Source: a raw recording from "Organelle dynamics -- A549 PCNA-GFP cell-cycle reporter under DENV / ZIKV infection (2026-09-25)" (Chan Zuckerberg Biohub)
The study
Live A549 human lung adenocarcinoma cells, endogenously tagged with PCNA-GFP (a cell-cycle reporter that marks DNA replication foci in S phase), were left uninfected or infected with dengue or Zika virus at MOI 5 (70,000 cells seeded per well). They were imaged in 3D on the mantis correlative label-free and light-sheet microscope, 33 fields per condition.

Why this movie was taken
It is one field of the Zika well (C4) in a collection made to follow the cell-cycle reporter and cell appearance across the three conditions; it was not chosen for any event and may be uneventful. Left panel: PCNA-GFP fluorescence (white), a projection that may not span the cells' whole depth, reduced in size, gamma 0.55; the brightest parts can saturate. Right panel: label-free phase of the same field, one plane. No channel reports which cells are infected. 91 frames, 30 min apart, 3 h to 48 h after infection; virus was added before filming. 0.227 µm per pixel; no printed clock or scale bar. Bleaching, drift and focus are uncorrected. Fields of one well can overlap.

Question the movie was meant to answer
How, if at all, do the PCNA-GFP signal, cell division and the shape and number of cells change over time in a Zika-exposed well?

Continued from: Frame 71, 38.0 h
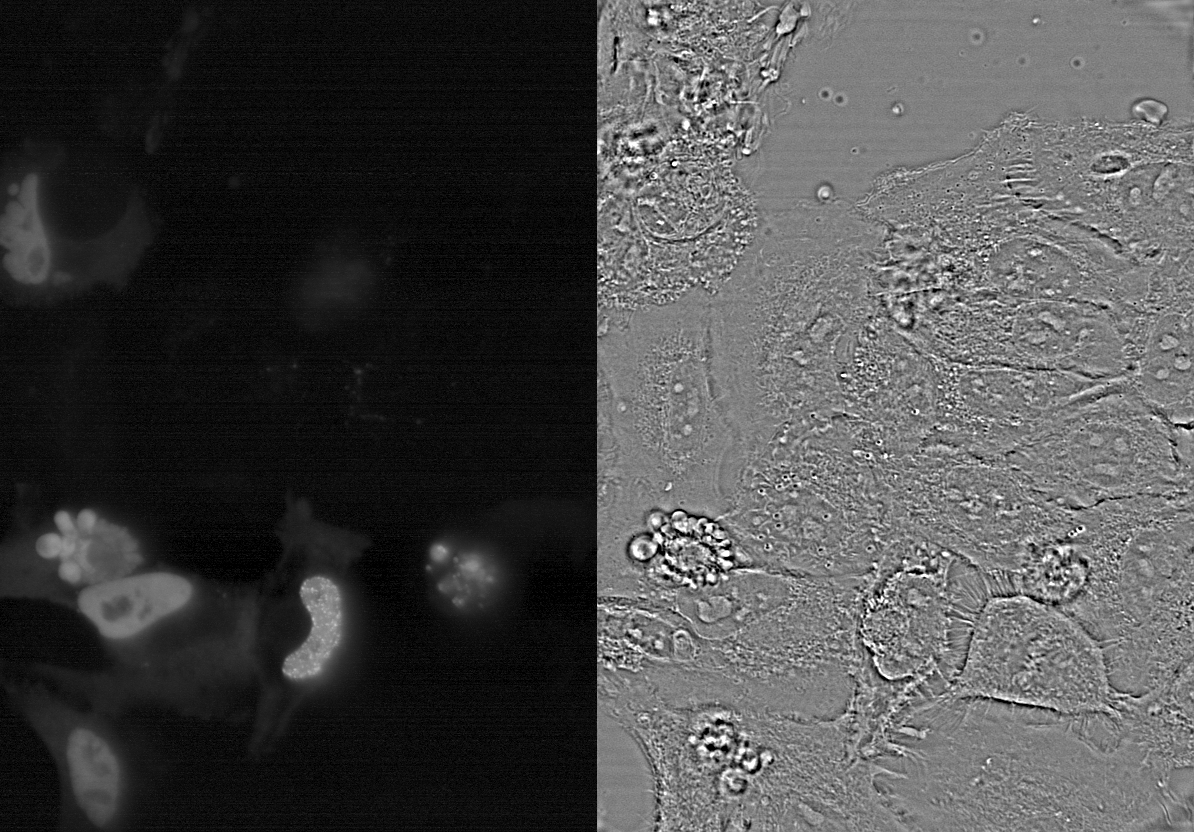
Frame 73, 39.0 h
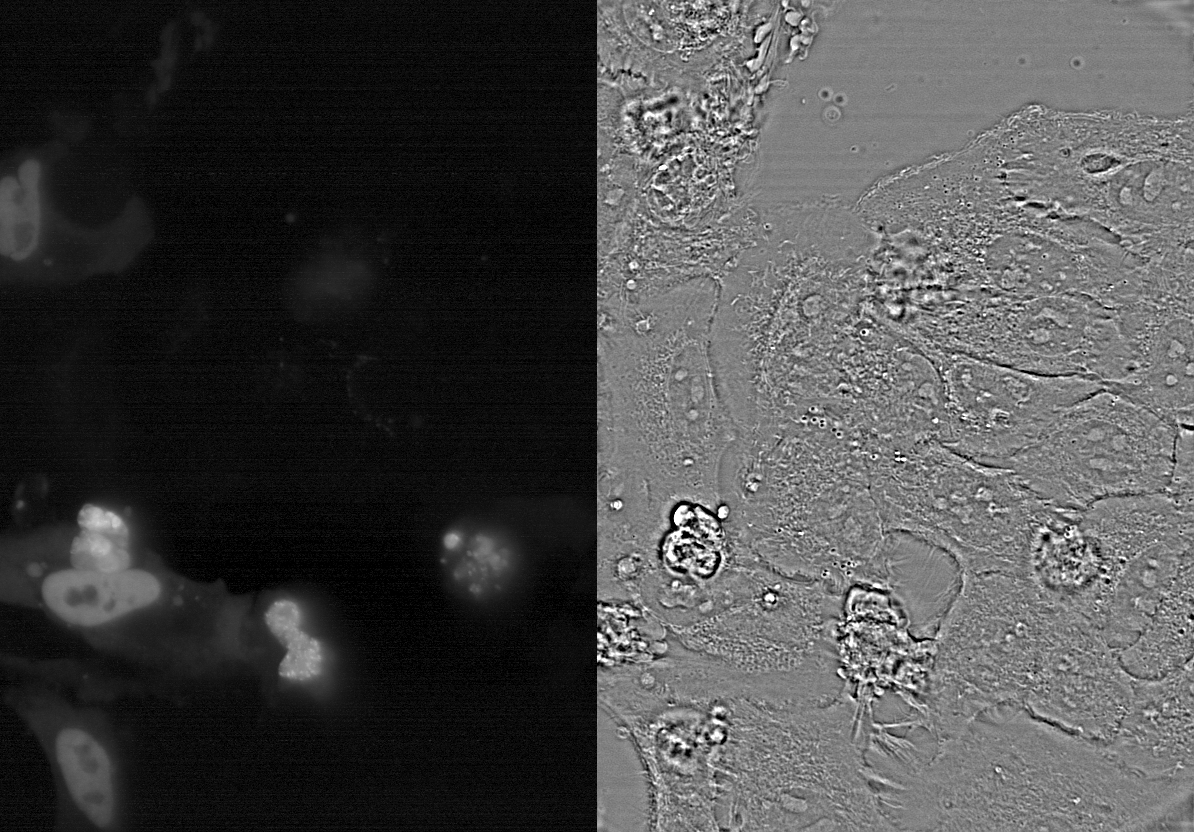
The replicating crescent-nucleus cell has abruptly collapsed with S phase unfinished. At 38.5 h it is still spread, but by 39 h it is a dense granular mass on retraction fibres, leaving bare space beside it. Its nucleus shortens and pinches into two lobes, probably squeezed by actomyosin. PCNA foci persist in both lobes, so the envelope has probably not failed; this is neither mitosis nor completed death. The cell recovered from contraction at 31.5 h, but the nuclear deformation is now more severe.

The blebbing tapered cell is almost certainly dead: it pulls in its large blebs by 38.5 h and condenses into a small mass with bright PCNA clumps, ruling against mitosis. The bright cell touching it and the other presumed sister, lower down, keep even nuclei.

The polygonal untagged neighbour has divided. At 38.5 h a cleft parts it into two flat bodies, and by 39 h each is respreading around its own nucleoli. Mitosis therefore still completes, right beside a dying cell. An untagged cell at the left edge suddenly becomes granular and compact, and cells in the upper group also contract; their fates are uncertain. Collapse is becoming more frequent, but whether Zika drives it cannot be determined here.

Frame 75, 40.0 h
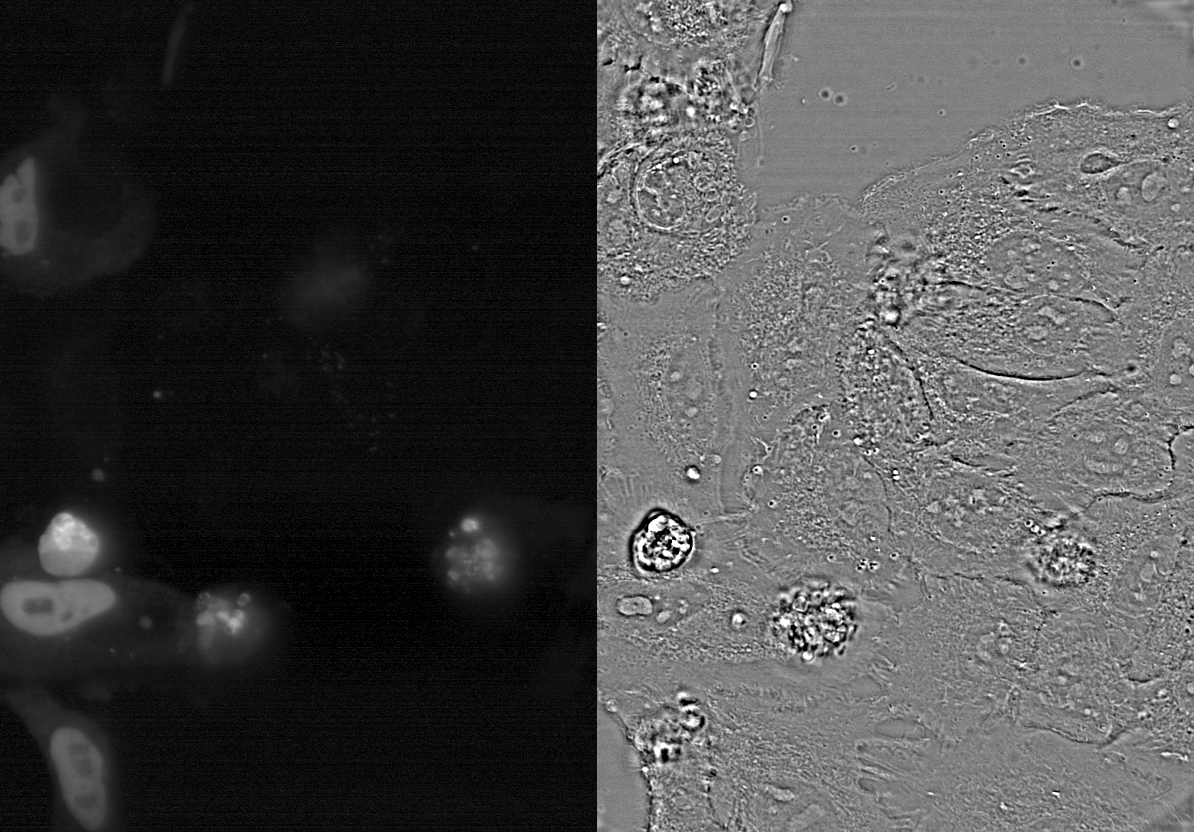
The crescent-nucleus cell is now dying with S phase unfinished, and this time its contraction does not reverse. Its two-lobed nucleus, still carrying replication foci at 39 h, condenses into one bright PCNA mass by 39.5 h. By 40 h it has broken into clumps and small ring-like bodies inside a rounded, heavily blebbed cell. Chromatin collapse followed by fragmentation within an hour fits apoptosis, probably caspase-driven, although no death marker confirms it. Neighbouring cells, including one of the two new daughters, spread into the bare space it left, keeping the sheet continuous; the daughters now show distinct nucleoli and a boundary between them.

The dead tapered cell rounds into a denser ball with lumpy PCNA at one side, while the bright cell beside it keeps an even nucleus, without foci.

A contracted upper-group cell respreads, so collapse is not always fatal. It reveals a sharply bounded round structure with internal inclusions, matching the PCNA-poor region beside the thinned tagged nucleus. This lies where the compact granular neighbour was being wrapped, so an engulfed or overlapped cell is the likeliest explanation, ahead of a large cytoplasmic compartment; infection remains unproven.

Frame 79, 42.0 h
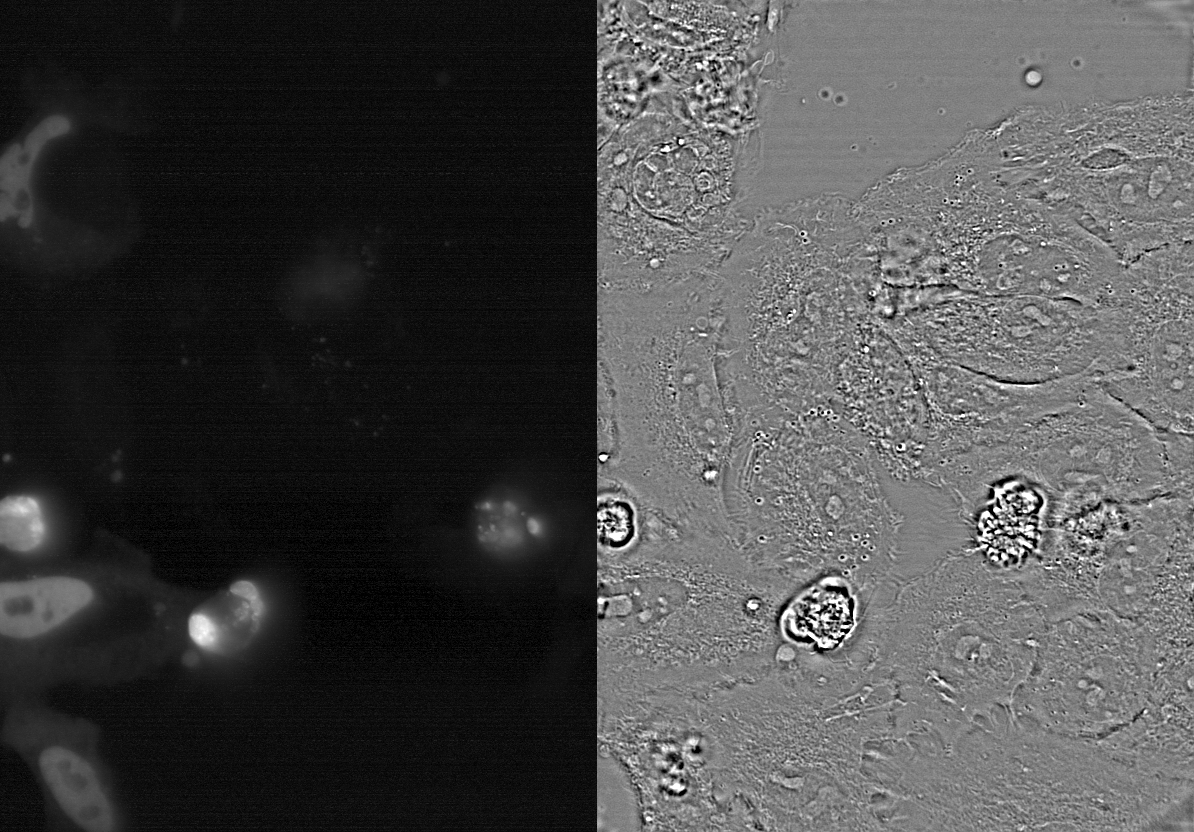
Cell death is spreading to untagged cells. The flat cell beside the old S-phase corpse keeps its nucleoli through 40.5 h, then collapses by 41 h into a heavily blebbed mass, drawing retraction fibres from a bare gap. By 42 h it is a compact, refractile ball, much as the crescent-nucleus cell became, so probably apoptotic, though recovery is not formally excluded. Neighbours only partly fill the gap.

The crescent-nucleus cell completes its collapse: blebs retract by 40.5 h, and its PCNA fragments sort into a bright compact body and an opposite cap, consistent with packaged nuclear debris. Its death now looks irreversible.

In the upper group, the thinned tagged nucleus extends into an arc around the round inclusion, and faint PCNA-positive cytoplasm encircles it. That favours a cell-in-cell arrangement, with the former granular neighbour enclosed, over simple overlap; a large vacuole is not excluded, and neither establishes infection.

The bright lower cell and the remaining presumed sister still lack foci. I see no mitosis.

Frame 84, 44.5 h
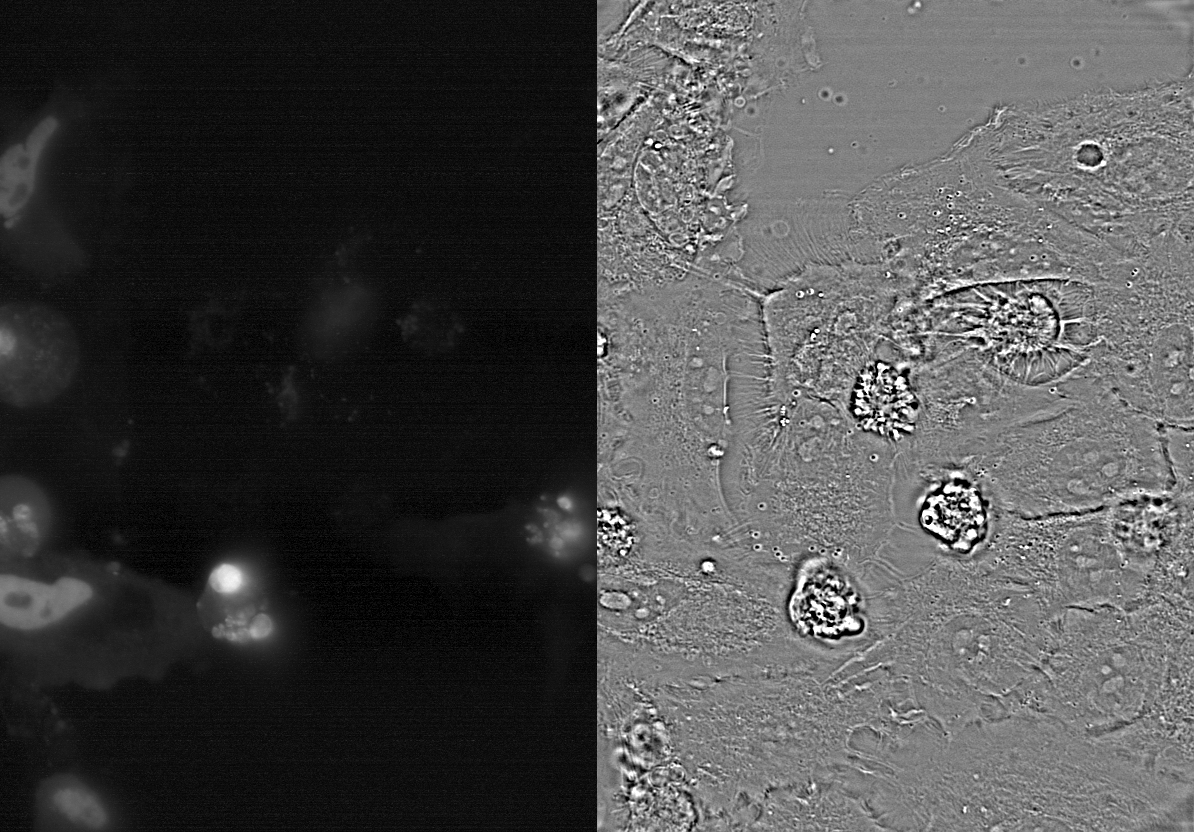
Collapse is now reaching the centre of the sheet, in untagged cells. At 44 h two adjoining granule-rich cells are still spread; by 44.5 h one is a dense granular ball, and the other has drawn in around its nuclear region, anchored by radial retraction fibres. Such speed suggests a surge of actomyosin contraction. Faint fluorescence condenses in both, probably crowded autofluorescent granules or weak PCNA. Death is likely for the ball but unproven for either.

The remaining presumed sister, the lowest tagged cell, also collapses. Even-nucleated at 43.5 h, by 44 h it is a shrunken, bubbling mass whose PCNA forms coarse bright patches, unlike replication foci, so it is probably dying without having entered S phase since 3 h. The dead tapered cell loses much of its bright PCNA between 43 and 43.5 h, leaving clumps in a paler, swollen round body; soluble PCNA is probably leaking through failing membranes, as in secondary necrosis. A second pale, swollen PCNA-positive body with a bright core appears above it at 43.5 h. The crescent-nucleus corpse and the cell that collapsed at 41 h stay compact, supporting death.

Not every contraction is death. In a lower untagged cell the nucleoli give way to a radial array at 42.5 h, the cell draws into a star at 43 h and is flat by 43.5 h, probably a mitosis, though the field edge hides the daughters. The surviving bright nucleus becomes notched but stays even. Infection remains unresolved.

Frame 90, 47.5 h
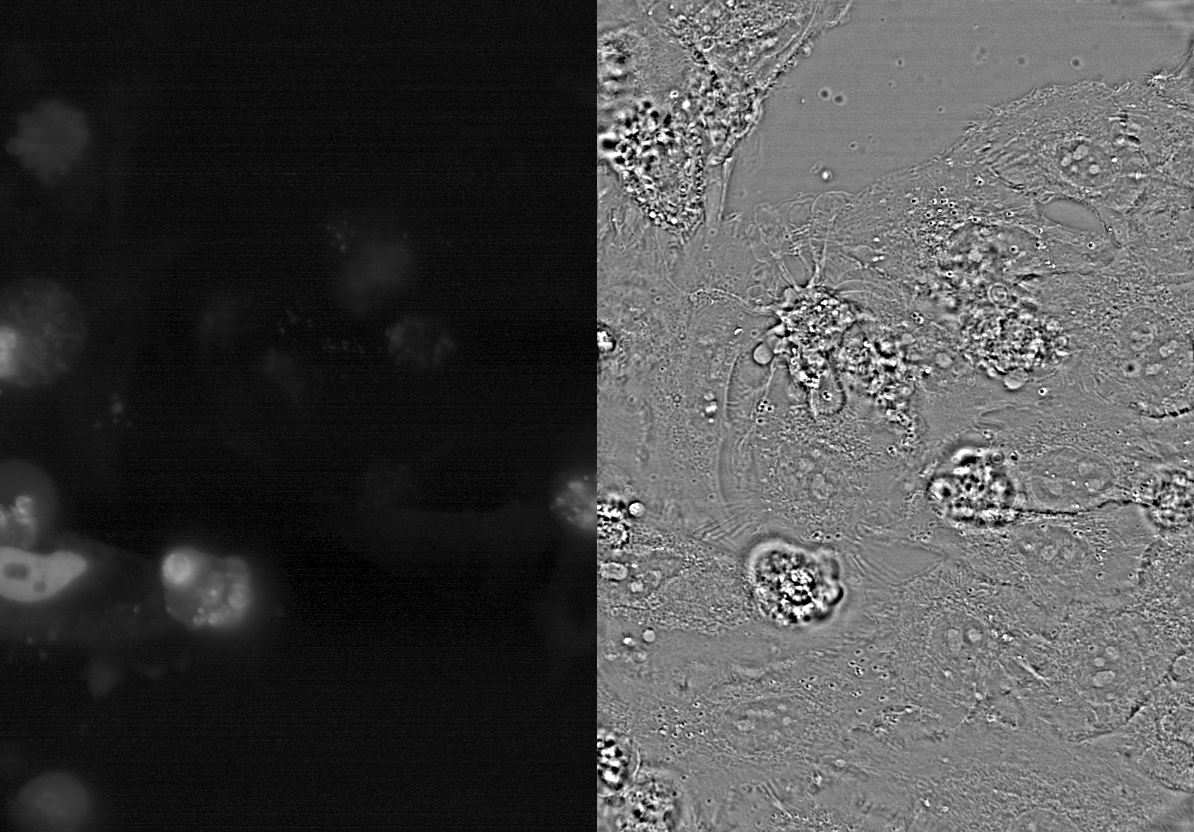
Collapse is still spreading through the sheet while existing corpses break down, yet cells still divide. In the upper group, the tagged cell keeps its thinned nucleus and round inclusion through 46.5 h. By 47 h it contracts into a coarse vesicular mass and both outlines vanish; by 47.5 h PCNA fills a dim, lobed body. The nuclear envelope has probably failed during death, because rounding for mitosis would be smoother.

In the crescent-nucleus corpse, the compact body holds its PCNA through 46.5 h, then abruptly pales to a ring as the surrounding remnant brightens. Internal membranes are probably becoming leaky as secondary necrosis begins. The lowest tagged cell does not recover: its patchy PCNA becomes a dim, diffuse round body by 46.5 h, supporting death.

Centrally, another granular cell draws in by 45 h, trailing retraction fibres. The dense ball loosens but does not respread, so its fate is less certain than I suggested; its fibre-anchored neighbour relaxes, then loses its clear nuclear outline by 47 h.

An upper-margin cell divides: it rounds on retraction fibres at 45 h and flattens by 45.5 h with a new boundary along one side, and by 46.5 h the visible daughter has a small nucleus with sharp nucleoli, its sister lying mostly beyond the field edge. The bright left-edge nucleus remains even, without replication foci. No marker ties these collapses to infection.

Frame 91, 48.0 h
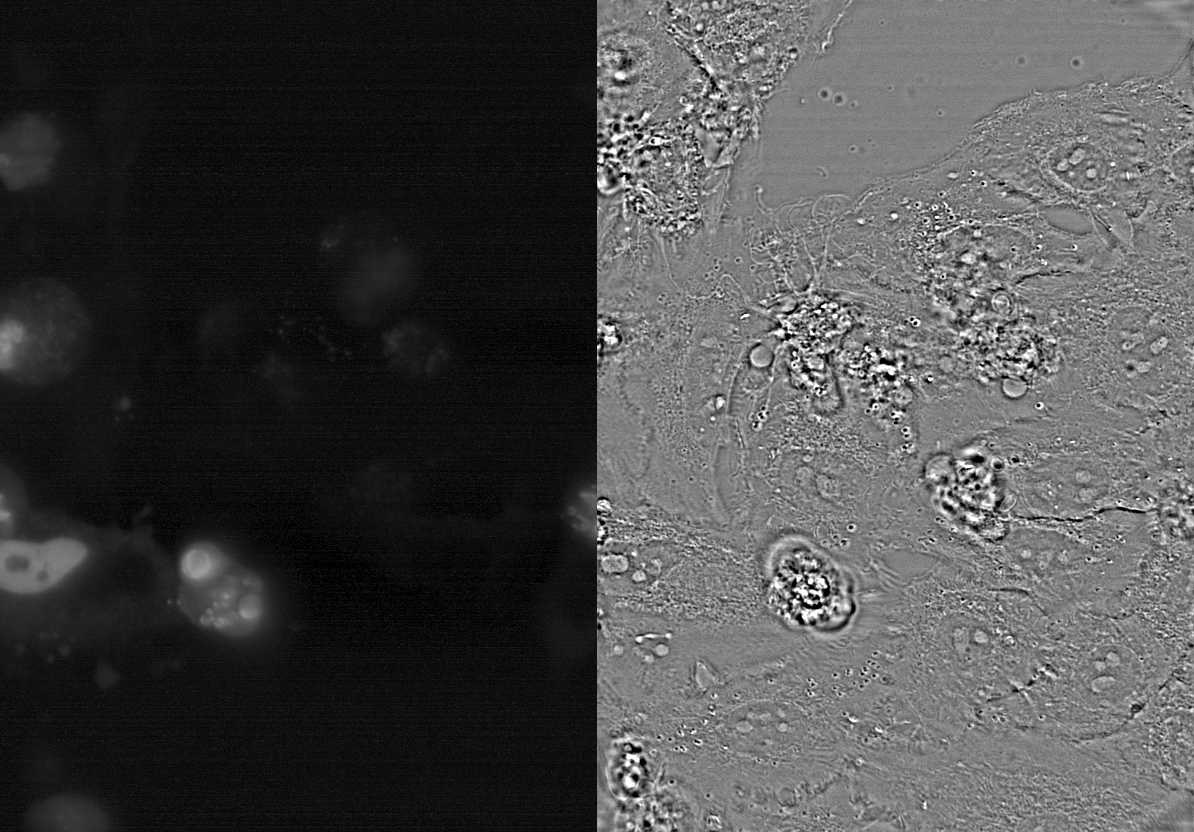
The surviving tagged cell at the left edge is still motile at the end of filming. Its nucleus keeps even PCNA without foci, while faintly PCNA-positive cytoplasm reaches toward the crescent-nucleus corpse and raises a small ruffle, probably by actin-driven protrusion. This is the bright lower cell of 3 h; with no foci and no mitosis in 45 h, it appears to have stayed out of the cell cycle or stalled in G1 or G2. The corpse shifts and turns, perhaps pushed by neighbours. Its compact body remains ring-like and the opposite cap gathers into a rounder body, but the outline stays refractile, so any membrane leakiness has not become lysis.

The collapsed upper-group cell loses phase contrast and its PCNA body shrinks, consistent with breakdown, though it is also drifting toward the edge. The central granular cells loosen, and one's clear bleb enlarges slightly; none clearly respreads. Around them, flat cells keep distinct nucleoli.

Overall, replication and division dominated early. Collapse and death became frequent after about 24 h, both during S phase and without visible foci, while occasional divisions continued to about 45 h. Without an infection marker, Zika remains only a possible cause.

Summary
A549 cells form a motile, adherent sheet in which PCNA reports DNA replication. Four tagged cells were clear at 3 h, all without foci. One formed foci by 11 h, showed peripheral, coarser foci around 19–20.5 h, lost them by 22 h and went through mitosis at 23.5–25 h, giving an S phase of about 11 h. The other three never formed foci before dying at 38 h, collapsing at 44 h or reaching the end of filming. A tagged cell that crawled in began replicating by 16 h, but collapsed by 26.5 h. Untagged or faintly tagged cells divided throughout, clearly at 7.5–9, 9–11, 15–16.5, 21–22.5, 28.5–29.5, 38–39 and 45–46.5 h. The sheet meanwhile spread into the lower gap.

From 24 h, cells increasingly contracted, blebbed and condensed. A replicating cell with a crescent nucleus collapsed at 39 h, its PCNA fragmenting by 40 h. Untagged cells followed at 41–45 h, and the visible daughter of the tagged mitosis at 47 h. This resembles apoptosis, with later membrane leakage in some corpses. At least one contraction reversed, and many flat cells survived to 48 h.

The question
The movie answers this partly. It describes the changes but cannot attribute them to Zika. PCNA changed from even (3 h) to replication foci (19 h, 31 h) in some cells, then to bright clumps, rings and diffuse remnants in dying ones (39 h, 48 h). Division was most frequent before 25 h but continued to about 45 h, so it was not blocked. Shape shifted from mostly flat cells to a mixture of flat cells and rounded, granular corpses (39 h, 48 h). Cell number cannot be judged, because drift and migration carried cells across the field edges. Two uninfected fields from the same experiment, sampled through 48 h, filled in and kept cycling without a comparable build-up of corpses. That makes filming or culture age less likely as the whole cause, but one Zika field without an infection marker cannot settle it.

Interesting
1. Two cells collapsed during, or possibly just after, replication. Replication stress could sensitise cells to death, but cells without foci also died. Confidence is low. Caspase and γH2AX reporters, scored by cell-cycle phase against viral antigen across all wells, would test this.

2. Three of the four starting tagged cells showed no replication for 34–45 h, as did the daughter born near 24 h until it died at 47 h, while neighbours divided. They may be arrested or quiescent, with or without infection. The absence of foci is clear; its cause and any link to death are unknown. Scoring S-phase entry per tagged cell in all three conditions, with p21 and viral antigen staining at the end, would test it.

3. A tagged cell wrapped around a compact granular neighbour from about 31.5 h; by 42 h its nucleus arched around that body and PCNA-positive cytoplasm encircled it until 46.5 h. This looks like a cell-in-cell event rather than a viral compartment, but one phase plane cannot prove enclosure. The crescent nucleus of the other cell has no such visible partner; there a Zika compartment beside the nucleus (described in other human cells, PMC13517270), a vacuole or squeezing all remain possible. Three-dimensional imaging with membrane, LAMP1, ER and viral NS protein labels would distinguish them.

